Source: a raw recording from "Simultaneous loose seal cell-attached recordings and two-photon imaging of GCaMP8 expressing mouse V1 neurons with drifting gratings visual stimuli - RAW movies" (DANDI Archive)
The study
The authors express jGCaMP8 or comparison calcium sensors by AAV (synapsin promoter) in layer 2/3 of mouse primary visual cortex. They combine two-photon imaging with loose-seal recording of one neuron to ask how quickly and reliably fluorescence reports action potentials.

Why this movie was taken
It is one of many such recordings, not chosen for its content. The mouse is lightly anaesthetised; jGCaMP8f brightens as calcium rises. Depth about 101 µm. Top: fluorescence; bottom: dF/F of the same field against each pixel's 25th percentile in the clip (black -12.2%, white +77.7%). The recorded putative pyramidal neuron lies about 40% from the left and 59% from the top of each panel. Gratings (1 Hz): 270° 1.8-3.8 s, 45° 5.8-7.8, 315° 9.8-11.8, 225° 13.8-15.8, 360° 17.8-19.8, 315° 21.8-23.8, 90° 25.8-27.8, 360° 29.8-31.8. Pipette spikes, s (count): 2.9 (1), 7.1 (5), 9.8 (2), 12.7-12.9 (7), 15.3-15.7 (4), 20.0 (1), 21.2 (3), 22.9 (1), 32.0-32.6 (14). Acquired at 122 Hz, 20 raw frames averaged per frame (about 0.16 s), 201 frames, 0-32.8 s; 0.42 µm pixels. Smoothed; no motion or bleaching correction; may be rotated or mirrored.

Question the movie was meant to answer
Does fluorescence of the recorded neuron, other cells or neuropil change during the clip, and how do any changes relate to the spikes and gratings?

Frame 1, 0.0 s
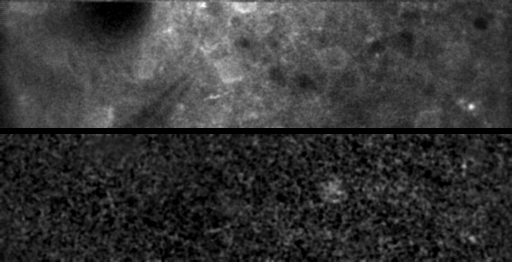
Layer 2/3 neurons of mouse visual cortex here carry jGCaMP8f, a calcium-binding fluorescent protein. Each action potential opens voltage-gated calcium channels; calcium enters, binds the sensor and brightens it, then buffers, pumps and exchangers bring the signal back down, typically within a few hundred milliseconds for this fast variant. The loose-seal pipette, probably the dark oblique streak ending beside the recorded neuron, reports that cell's spikes directly, so its fluorescence can be checked against them while gratings recruit orientation-tuned neurons.

Somata lie in a felt of labelled dendrites and axons, the neuropil. Some show a bright cytoplasmic rim around a dimmer centre, as expected when the sensor is kept out of the nucleus. The large dark area is probably a blood vessel or its shadow, and the small dark discs are unlabelled cells or capillaries in cross-section.

No grating is on yet and the pipette records no spike until 2.9 s. Accordingly, the recorded soma shows no clear dF/F rise. The network is not silent, though: a ring-shaped neuron some distance away on the side opposite the pipette is already above its baseline, suggesting spontaneous firing. A thin process near the recorded cell and a small bright spot are weakly raised too, but one frame cannot separate calcium from slight movement there.

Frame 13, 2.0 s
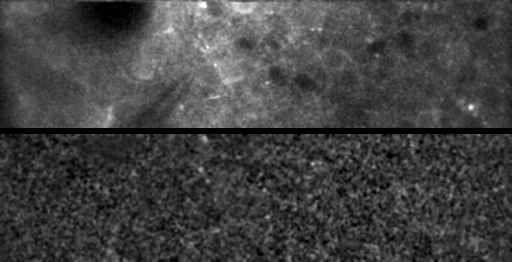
The spontaneously active ring-shaped neuron has cleared its calcium. Its dF/F rise falls from about 18% to 7% by 0.3 s, returns weakly as a faint ring at 0.8-1.1 s and is nothing distinct now, which fits a brief spontaneous burst and perhaps a few later spikes, with pumps and exchangers extruding calcium and the sensor unbinding.

The 270° grating has been on for about 0.2 s, yet no soma brightens clearly and the neuropil is only slightly higher than before onset. The recorded soma also stays at baseline, in agreement with the silent pipette. Any visual drive so far is too weak, or too early, to show somatically at this averaging.

Small puncta now stand out, some strung along a line toward the recorded cell. They could be active boutons or spines; sideways tissue displacement is too small to explain them, although a slight change of depth cannot be excluded. One punctum was already raised at 1.6 s, before the grating, so it cannot be stimulus-evoked.

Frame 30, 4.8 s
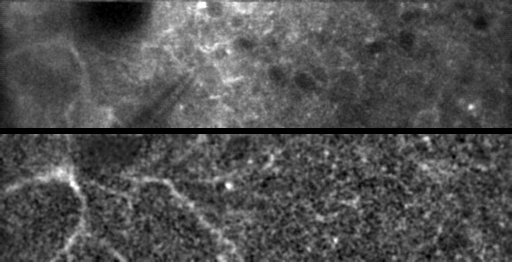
At least one dendritic arbor has just filled with calcium, about 1 s after the 270° grating ended. Long branching processes beside the vessel are faint at 4.6 s and strongly raised at 4.8 s, including a thick branch point and a strand running past the recorded neuron. Such extensive, near-simultaneous signals suggest back-propagating spikes or a regenerative dendritic spike rather than isolated synaptic inputs; in apical tufts of deeper neurons in awake mouse visual cortex, calcium transients usually span all branches together [PMC6974354]. Their parent somata are not visible and may lie deeper. Neuropil rises with them, from baseline at 4.1 s to about 14% at 4.6-4.8 s, so a wider burst of network activity is likely.

The pipette is silent from 2.9 to 7.1 s, so the recorded cell's own spikes cannot explain this. Its single spike at 2.9 s left at most a 4% somatic rise at 3.0 s, barely above noise.

During the grating, several thin processes and puncta rose at 2.3-2.6 s, and neuropil stayed lifted from about 2.0 to 3.6 s, peaking near 10% before returning to baseline by 4.1 s. That timing fits visual drive, though one trial cannot prove it.

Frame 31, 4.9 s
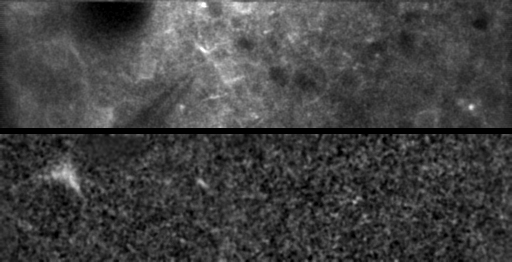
The arbor's thin branches lose their calcium signal within one frame, about 0.16 s, while the thick branch point stays raised. This fits a brief spike-driven calcium entry: thin dendrites clear calcium quickly thanks to their high surface-to-volume ratio, and jGCaMP8f is fast enough to follow, with a half-decay near 40 ms after a single spike in slice boutons [PMC12045362]. The thicker compartment has less membrane per volume and should clear more slowly.

Movement is a weaker explanation. The tissue shifts sideways by well under 0.1 µm between these frames, and resting cells, the pipette shadow and the bright distant punctum keep their pattern, although a small change in depth cannot be fully excluded.

A short rod near the recorded cell is now raised, after the arbor's peak. It may be a separate dendritic or axonal segment that fired slightly later; one frame cannot settle its origin.

Neuropil is already falling, from about 14% to 6%, so the wider burst of activity is ending too. The recorded soma stays at baseline, matching its silent pipette.

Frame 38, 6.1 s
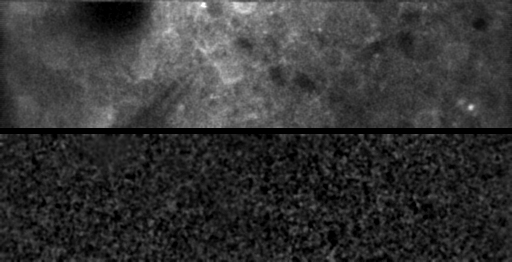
The thick branch point beside the vessel clears its signal in two stages: strong at 4.9 s, down to about a third by 5.1 s, then lingering at 10-14% until 5.6 s and gone by 5.9 s. A fast fall with a slower tail fits calcium being pumped out and jGCaMP8f unbinding, more slowly here than in the thin branches because a thicker compartment has less membrane per volume. A few further spikes during the tail could also hold it up. A structure sliding through focus would not be expected to decay this way while neighbouring cells stay in place.

The fine process and short strand near the recorded cell have also lost contrast by 6.1 s, as their own calcium clears.

The 45° grating has been on for about 0.3 s, but no soma or process rises clearly and the neuropil is at baseline, so any early drive is too weak, or outside this plane, to detect. The recorded neuron stays at baseline, as its silent pipette predicts.

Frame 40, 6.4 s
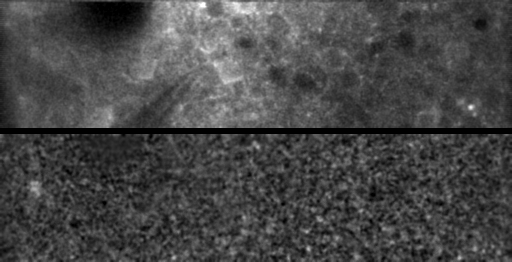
The neuropil lifts during the 45° grating: dF/F rises across much of the field to about 5% at 6.2 s and 10% at 6.4 s, roughly 0.4-0.6 s after onset. Neuropil pools calcium from many unresolved axons and dendrites, so a weak, diffuse rise fits many inputs becoming active together without strong firing in any one visible soma. In other mouse visual cortex recordings, neuropil follows gratings more reliably than single cells, especially under light anaesthesia [PMC5519560]. Neuropil also lifted during the 270° grating, but an even larger lift came between gratings at 4.6-4.8 s, so visual drive is plausible rather than shown. The tissue hardly moves over these frames, which makes a movement artefact unlikely.

On the far side of the vessel from most somata, a compact patch rises at 6.4 s, having been indistinct at 6.2 s. It may be calcium in a small or partly out-of-plane neuronal compartment, though its persistence needs checking. The faint line beside the vessel is too weak to call activity.

The recorded soma shows no distinct rise above its surroundings, in keeping with a pipette silent until 7.1 s.

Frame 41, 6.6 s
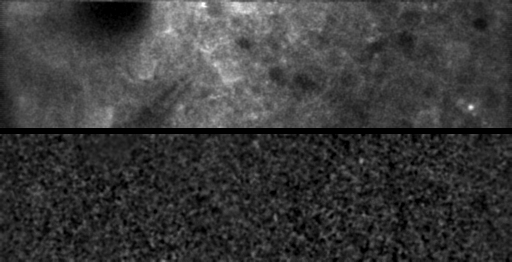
The neuropil's broad rise ends within one frame, about 0.16 s: dF/F drops from about 10% to 2% across nearly the whole field, although the 45° grating stays on until 7.8 s. A brief, synchronous volley of input followed by fast calcium clearance and jGCaMP8f unbinding would do this, and a 1 Hz grating can drive responses in pulses. Spontaneous volleys are an equally good source, since similar lifts occur with no grating. Cell outlines look softer as the fine processes around them dim, but the tissue does not measurably shift and unlabelled cells keep their shape, so movement explains the fall less well. A return about 1 s later would favour visual drive.

The compact patch beyond the vessel also fades to near noise, so it was brief or out-of-plane. One small punctum is raised, but a single frame is weak evidence for an active bouton or spine. The recorded soma stays at baseline, matching its silent pipette.

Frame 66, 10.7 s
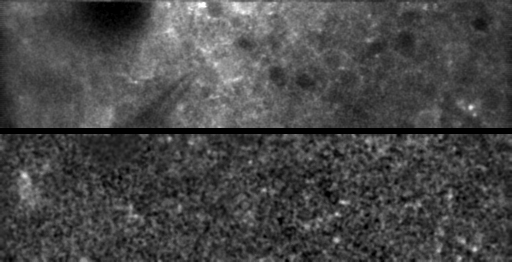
The recorded neuron fires a burst, and its calcium finally reveals it. At 7.2 s, just after the pipette logs five spikes and late in the 45° grating, its soma rises about 42% as a cytoplasmic rim around a dimmer, probably sensor-poor nucleus. Closely spaced spikes admit calcium faster than it is cleared, so their signals sum. It is down to about 13% by 7.4 s and 4% by 7.9 s. The two spikes at 9.8 s add a much smaller but detectable rise, about 9% at 9.8 s and 7% at 10.0 s.

Another soma, beside the bright punctum far from the pipette, fires in two bouts between gratings: it flares at 8.0 s, about 0.2 s after the 45° grating ends, nearly clears, then flares more strongly at 9.2-9.3 s and leaves a residue at 10.0 s. The second bout is probably spontaneous; the first could be an offset response. The distant ring-shaped soma is weakly raised at 10.0 s, 0.2 s into the 315° grating, too faint to call tuned.

From 10.3 s a patch beyond the vessel rises, and neuropil and puncta are now lifted as well. With the tissue steady, synaptic drive by the 315° grating is the likelier reading.

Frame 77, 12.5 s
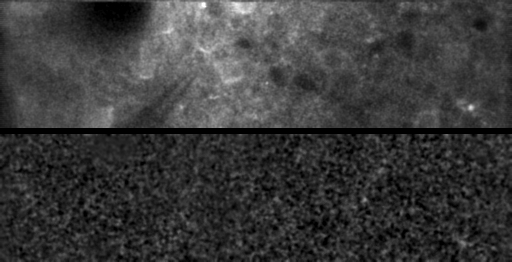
Activity in this patch of cortex builds through the 315° grating and falls away after it ends. Neuropil dF/F climbs from about 5% near onset to 13% at 11.8 s, halves by 12.1 s and is near baseline now, 0.7 s after offset. This fits sustained synaptic drive ending and calcium being cleared.

Local compartments do not act together. The patch beyond the vessel, already up at 10.3-10.7 s, fades at 11.0 s, returns strongly at 11.3-11.6 s and is gone by 12.1 s. Its two pulses are about 1 s apart, as expected if it follows the 1 Hz stimulus, though two cycles are few. A soma at the field edge near the vessel brightens around its rim at 11.0 s and clears within 0.3 s, so it probably fired briefly. A second patch, on the recorded cell's other side, builds weakly, peaks at 11.8-12.0 s as the grating ends and has disappeared by now. Their different timing favours local calcium, perhaps in out-of-plane somata or dendritic clusters, over one shared movement.

A crescent, probably part of a somatic rim, is raised at 11.5-11.8 s. The recorded soma stays at baseline, matching its silent pipette.

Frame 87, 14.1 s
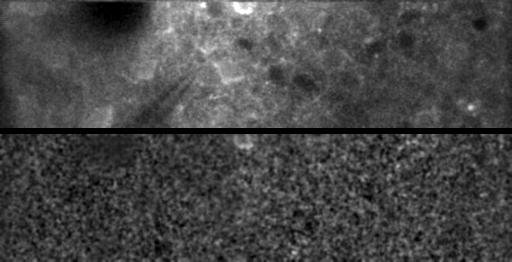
The recorded neuron fires its second strong burst, this time between gratings, so the trigger is probably ongoing network activity rather than the stimulus. As the pipette logs seven spikes at 12.7-12.9 s, calcium builds as a faint somatic ring from 12.6 s, then peaks at 13.0 s, about 46% and strongest in the cytoplasmic rim. It falls to 20% at 13.1 s and 11% at 13.3 s, with a tail of about 6% to 13.6 s. In slice boutons jGCaMP8f's half-decay slows from about 40 to 120 ms after ten spikes [PMC12045362], so sensor unbinding may contribute to this tail besides slow extrusion.

The abutting soma stays flat at the peak, which argues against movement or shared neuropil signal. At 13.1 s, however, it brightens faintly around its own rim for one frame, so it may have fired weakly just after its neighbour. Bursts report clearly here, whereas the pair of spikes at 9.8 s was barely visible.

The 225° grating starts at 13.8 s. By 14.1 s the soma at the field edge near the vessel, which also brightened during the 315° grating, lights up around its rim, probably because it is firing; one onset cannot establish tuning. The recorded neuron has no new spikes, and neuropil reaches about 10% at 14.1 s.

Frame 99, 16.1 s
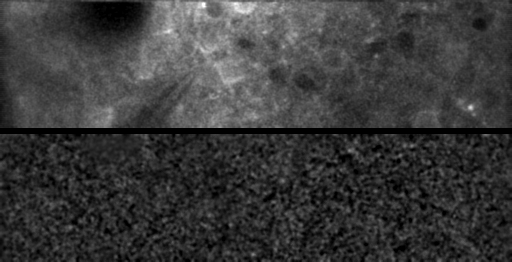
The recorded neuron fires again, this time late in the 225° grating, and its calcium follows the pipette. Four spikes fall at 15.3-15.7 s; the soma lights up about 18% as a cytoplasmic rim at 15.4 s, dips, shows a smaller second bump of about 9% at 15.7 s and keeps a residue near 5% at 16.1 s. So four spikes, or the first few of them, are enough to show here, and the second bump fits the later ones.

The 45° and 225° gratings share one orientation but drift in opposite directions, and each brought a burst about 1.3-1.5 s after onset. Orientation-tuned drive locked to the 1 Hz cycle is plausible, but with one trial each and a burst between gratings, it remains a guess.

The soma near the vessel is quiet by 14.4 s, so its firing at 14.1 s was brief. Neuropil lifts to about 12% at 14.8 s, falls to 3% by 15.1 s, lifts again to 10% at 15.4-15.6 s and is low after the grating ends, suggesting intermittent input. The patch beyond the vessel is only weakly raised at 15.6 s, far less than during the 315° grating. A spot beside the bright distant punctum rises at 15.4-15.7 s, possibly a bouton.

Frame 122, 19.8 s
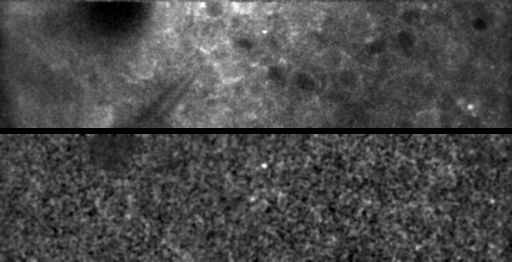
The ring-shaped neuron fires first, in the gap between gratings: its soma rises about 18% at 16.6 s and stays weakly raised to 17.2 s while neuropil is at baseline, so this is probably spontaneous. The recorded neuron has no spikes from 15.7 to 20.0 s and stays at baseline once its last residue clears.

The 360° grating then activates individual fine processes. A short rod beside the recorded neuron begins to rise at 17.9 s, holds 40-50% from 18.0 to 18.5 s and has faded by 19.2 s. It rises almost alone, so calcium entry into a dendritic segment or axonal swelling is likely, and the silent pipette excludes this neuron's own spikes as its cause. A beaded strand, its beads suggesting axonal boutons, follows at 18.2-18.7 s and returns more weakly at 19.2-19.3 s. A punctum is strong at 18.4-18.9 s, much weaker at 19.0-19.5 s, and strong again at 19.7-19.8 s. Pulses about 1 s apart fit the 1 Hz grating.

Further puncta and a long process beyond the vessel join at 18.5 s, with a weak neuropil lift then and at 19.8 s. The different onsets and steady tissue argue against a focus shift. One trial cannot establish tuning.

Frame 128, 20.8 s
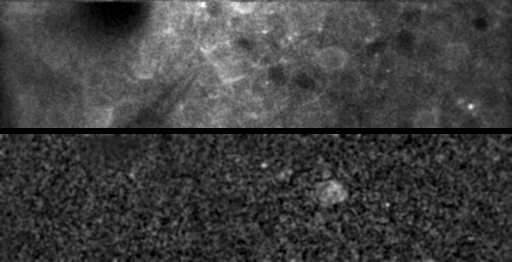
A neuron on the side of the recorded cell away from the pipette fires in the gap between gratings. It is the ring-shaped neuron that was spontaneously active at the start and again at 16.6 s. Its soma is indistinct at 20.3 s, a faint haze at 20.5 s, raised about 27% at 20.7 s and still 24% at 20.8 s. A fast rise that then holds suggests several closely spaced spikes, with calcium entry outpacing removal. The rise fills the whole soma while its neighbours stay flat and the tissue is steady, which favours calcium over movement. It comes about 0.7-0.9 s after the 360° grating ended, so spontaneous firing is more likely than a direct visual response.

The recorded neuron's single spike at 20.0 s leaves no distinct somatic rise, below detection here. Neuropil falls from its 11% lift at 19.8 s to about 5-6% and holds there until 20.7 s. The punctum that pulsed during the grating disappears by 20.2 s, then returns at 20.7-20.8 s, so repeated bouton activity is likely and does not need a grating. A thin strand near the recorded cell shows only at 20.5 s, too briefly to interpret.

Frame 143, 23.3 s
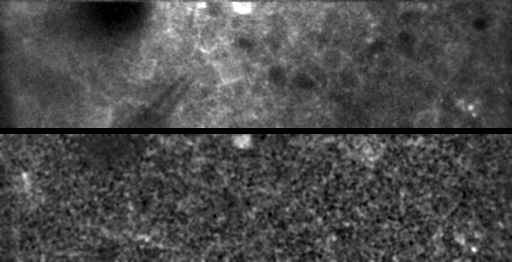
The recorded neuron's three spikes at 21.2 s are enough to reveal it: its soma rises about 21% at 21.3 s and is near baseline by 21.6 s. Its single spike at 22.9 s adds only about 5% at 23.0 s, just above noise. The ring-shaped neuron decays to a trace at 21.3 s, then rises again to 16-18% at 21.5-21.8 s, so it fires in separate bouts.

After the 315° grating starts at 21.8 s, different cells fire in turn. The soma below the distant bright punctum flares at 22.0 s and is quiet by 22.5 s. The soma at the field edge near the vessel, which fired briefly in the first 315° trial, saturates dF/F by 22.8 s, probably in a strong burst, and is partly cleared now. The short rod beside the recorded cell, active in the 360° trial, rises just before it at 22.6 s and peaks with it at 22.8-23.0 s; a shared origin is unproven.

The patch beyond the vessel rises at 22.5-22.6 s, weakens, and returns now, about 0.7 and 1.5 s after onset. The first 315° trial also brought two pulses about 1 s apart, strengthening the case for visual drive at the 1 Hz cycle. Neuropil climbs to about 11%, and distant puncta rise too.

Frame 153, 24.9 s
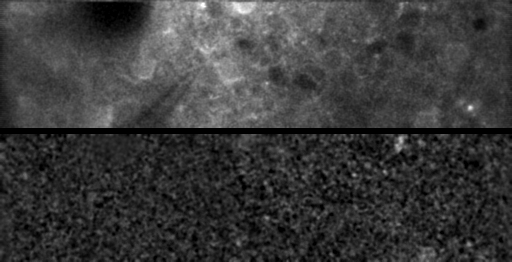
The neurons driven during the 315° grating quieten around its end at 23.8 s, while another cell fires into the gap. The patch beyond the vessel peaks at 23.4 s, is already declining at 23.6-23.8 s, weak by 24.1 s and gone by 24.4 s. This second pulse repeats the timing of the first 315° trial, about 1.6 s after onset, so visual drive looks more likely, though two trials cannot establish tuning. The second patch, which rose late in the first 315° trial, is weakly raised again at 23.8-23.9 s.

The soma at the field edge falls to about 25% at 23.6 s, then fires a second strong burst at 23.8-23.9 s, straddling the grating's end; only a trace remains now.

The soma below the distant bright punctum flares at 24.1-24.3 s as a strong rim around a dim nucleus, and a short process beside it, perhaps a proximal dendrite, brightens with it. Having also fired at 8.0, 9.2 and 22.0 s, it is probably spontaneously active, though an offset response is possible.

Two puncta stay raised from about 24.1-24.3 to 24.6 s, possibly active boutons. The recorded neuron and its pipette stay quiet. Neuropil stays near 12% until 24.4 s and only then falls to about 2%.

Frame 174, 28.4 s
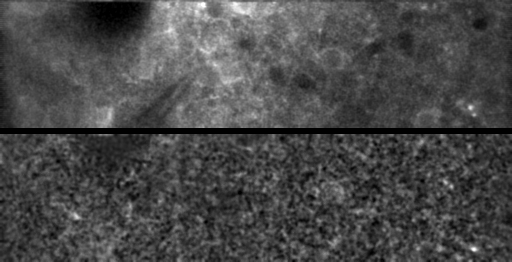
The 90° grating (25.8-27.8 s) recruits little visible activity here. Neuropil shows only brief weak lifts, no soma fires clearly, and the patch beyond the vessel that pulsed in both 315° trials stays at baseline throughout. That contrast fits orientation-selective drive of the patch, though this is a single 90° trial. The soma below the distant bright punctum has cleared its calcium by 25.6 s. A punctum near it is raised at 25.6 and 26.1 s, starting before the grating, so its activity is not simply stimulus-evoked. One thin curved process brightens briefly at 27.7 s.

Stronger signals return only after offset. A soma beside the vessel, near the pipette shaft, rises about 15% at 28.2 s and is already fading by 28.4 s, so it probably fired briefly. Neuropil lifts broadly to about 10% by 28.4 s, with a short process beyond the vessel, distant puncta and, weakly, the ring-shaped neuron. Spontaneous or offset-related input would explain cells and neuropil rising together; the tissue does not measurably shift, so movement is unlikely, though a small change of depth cannot be excluded. The recorded neuron shows no distinct rise, matching its silent pipette.

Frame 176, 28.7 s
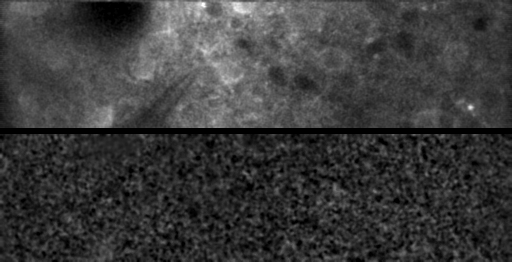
The brief lift after the 90° grating ends within about 0.3 s. Neuropil dF/F drops from about 10% to 3% by 28.5 s and is low at 28.7 s, and the short process beyond the vessel is lost in the first step. The ring-shaped neuron's weak rise shrinks too. Fast calcium clearance and jGCaMP8f unbinding account for signals this short, and the tissue does not measurably shift over these frames, so movement is not needed to explain them.

The soma beside the vessel clears more slowly: after its rise at 28.2 s it still holds about 5-7% at 28.5-28.7 s. A somatic compartment has less membrane per volume than thin processes, so slower extrusion is expected, and a few further spikes could add to it.

The second punctum beside the bright one is weak at 28.5 s and gone at 28.7 s, compatible with decaying bouton calcium. The recorded neuron stays at baseline, matching its silent pipette, and with no grating on, no soma fires strongly.

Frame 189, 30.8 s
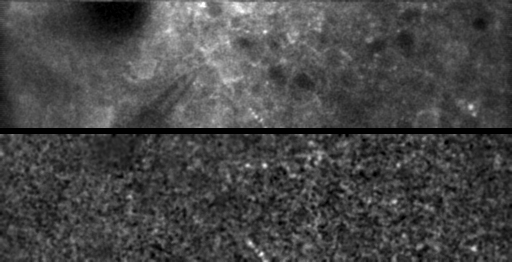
A fine axon-like process becomes active early in the second 360° grating, which began at 29.8 s. Its beads show faintly at 30.5 s and strongly now, while the background between them hardly changes, as expected if spikes open calcium channels in a row of presynaptic boutons. It lies exactly where the beaded strand rose in the first 360° trial, so the same process is probably driven again. A punctum that pulsed in that trial also rises from 30.5 s and is joined by a neighbour now, along with a cluster of fine processes and a weak neuropil lift. The same structures returning with the same grating 12 s later favours visual drive over movement, though two trials do not establish tuning. Not everything repeats: the rod beside the recorded neuron, bright in the first trial, stays at baseline.

Before the grating, the ring-shaped neuron is weakly raised at 28.9-29.0 s, probably firing spontaneously, and is quiet by 29.2 s. Two separate puncta near the dark cells rise only at 30.2 s, too briefly to interpret. The recorded neuron stays at baseline, matching its silent pipette.

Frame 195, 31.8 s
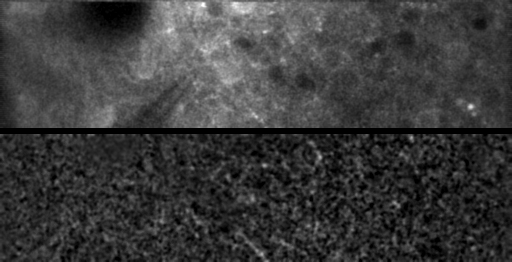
The beaded process keeps firing through the rest of the 360° grating. Its beads are strongest from 30.8 to 31.5 s with a brief dip at 31.3 s, and still hold about two thirds of their peak at 31.6-31.8 s as the grating ends. jGCaMP8f should largely clear a single spike's signal within one or two frames, so repeated spikes replenishing bouton calcium are likely. The tissue is steady meanwhile, so the signal does not come from movement. At 31.8 s a faint, continuous line replaces the separate beads, perhaps residual calcium between boutons.

A punctum among the dark cells, already raised at 30.5 s, peaks near 31.2 s at about 50%, persists to 31.6 s and is fading now, as expected of a repeatedly active bouton or spine. It was also active in the first 360° trial. Several fine processes from that trial are raised in the same places as well, so they probably belong to axons or dendrites driven by this grating. Neuropil has lost its weak lift by 31.2 s. The recorded soma shows no distinct rise, matching a pipette silent until 32.0 s.

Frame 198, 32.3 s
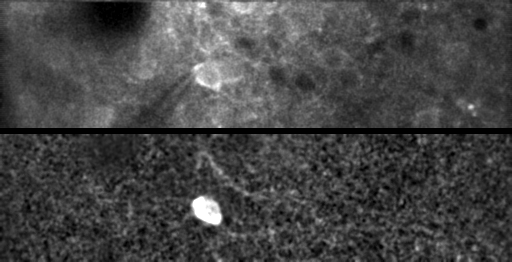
The recorded neuron fires its strongest burst of the movie so far, starting about 0.2 s after the 360° grating ended, so an offset response or spontaneous network drive is plausible. As the pipette logs 14 spikes from 32.0 to 32.6 s, its soma goes from a faint haze at 32.0 s to a clear rise of about 24% at 32.1 s, then exceeds the dF/F display limit over much of its area by 32.3 s. Calcium is entering faster than it can be extruded, so successive spikes sum. The fluorescence still shows a bright cytoplasmic rim around a dimmer nucleus, and the abutting soma does not rise with it; movement therefore cannot explain the signal.

A thin process curving past the soma also appears at 32.3 s. Back-propagating spikes may be filling one of this neuron's dendrites, but no connection is visible, and another cell's process remains possible.

The line left by the beaded process is gone by 32.0 s, as expected soon after the grating ends. Neuropil lifts from about 2% at 32.0 s to 8% at 32.3 s, similar to other brief lifts, so a wider volley of input may accompany the burst, although no other soma fires clearly.

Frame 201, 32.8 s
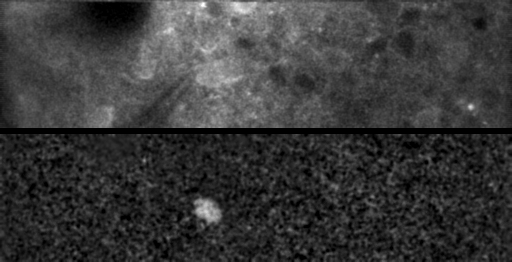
The recorded neuron's long burst probably comes as at least two clusters of spikes rather than one steady train. Its soma falls from above the dF/F display limit at 32.3 s to a moderate rise of about 32% at 32.5 s, exceeds the limit again at 32.6 s, and is moderate now. The pipette's 14 spikes span this period but their individual times are not given. The dip fits a pause in which pumps and jGCaMP8f unbinding outpace entry, and the present fall follows the last spikes at about 32.6 s. Soma and surroundings do not shift between these frames, so movement does not produce the dip.

At the second peak a faint thin process leaves the soma's end farthest from the pipette tip, probably a proximal dendrite or axon invaded by the spikes. The curved process seen at 32.3 s is gone by 32.5 s and does not return at the second peak, which weakens my suggestion that it was this cell's dendrite. Neuropil also falls back by 32.6 s and does not rise at the second peak.

The abutting soma stays flat. The clip ends with the soma's calcium still partly uncleared.

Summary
Action potentials open voltage-gated calcium channels in these layer 2/3 neurons. Calcium entering brightens jGCaMP8f, then buffering, extrusion and sensor unbinding restore baseline. When spikes come faster than clearance, their signals sum, so the recorded neuron stands out after bursts: five spikes (7.2 s, about 42%), seven (13.0 s, 46%), four (15.4 s, 18%), three (21.3 s, 21%) and fourteen (32.0-32.8 s, above 60%). The shorter bursts clear mostly within half a second, some with a weak tail of up to a second; the last is still clearing when the clip ends.

Other neurons fire on their own schedules. A ring-shaped neuron is active at 0.0, 16.6, 20.7 and 21.5-22.0 s, and the soma below the distant bright punctum flares at 8.0, 9.2, 22.0 and 24.1 s, so ongoing activity persists under light anaesthesia. A dendritic arbor lights up between gratings at 4.8 s. Some structures follow the stimulus: a patch beyond the vessel pulses twice in both 315° gratings, a soma at the field edge fires briefly in the first (11.0 s) and strongly in the second (22.8-23.9 s), and a beaded, probably axonal process is active in both 360° gratings. Neuropil rises and falls by up to 14%, sustained in both 315° gratings but also between gratings. Sideways movement stays below about 0.2 µm and cannot explain these signals; small depth changes cannot be fully excluded.

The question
Partly answered. For the recorded neuron the answer is clear: its soma brightens with every burst of three or more spikes, while its abutting neighbour stays flat except for one faint frame at 13.1 s. The pair at 9.8 s gives a small rise of about 9%. Single spikes give 4-5% at 2.9 and 22.9 s, barely above noise, and nothing distinct at 20.0 s, which does not show that the sensor missed them at its full rate. Other cells change during and between gratings. For fine processes, the grating matters: the pattern of active structures repeats between the two 360° trials (correlation about 0.65) and the two 315° trials (about 0.6), against about 0.1 for typical pairs of periods. Tuning remains unsettled, since directions have only one or two trials, some of the recorded neuron's bursts fall between gratings, and neuropil also lifts without a grating (4.8, 28.4 s).

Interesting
1. The patch beyond the vessel pulses twice in each 315° grating (10.3-10.7 and 11.3-11.6 s; 22.5 and 23.4 s), about 1 s apart, as if following the 1 Hz cycle, and not at 90° or 360°. It may be a tuned soma or dendritic cluster outside the plane. Confidence in visual drive is moderate; weak brief rises also came at 6.4 s (45°) and 15.6 s (225°). Many randomised repeats, a change of temporal frequency and a z-stack would test it.

2. The beaded process rises at the same place in both 360° gratings (18.2-19.3 and 30.5-31.8 s), with a punctum and several fine processes, so one set of axons or dendrites is probably driven repeatedly. I am fairly confident of calcium and of the repeat, unsure of tuning. The rod beside the recorded cell was active at 360° and then in the second 315° trial but not the second 360°, so not every structure is reliable. More repeats would sort them.

3. The recorded soma's last signal dips at 32.5 s between two equal peaks, suggesting clustered firing with a pause. Confidence is moderate to good. The individual spike times and unaveraged 122 Hz fluorescence should settle it; whole-cell recording could then ask whether synaptic drive or intrinsic conductances set the pause.

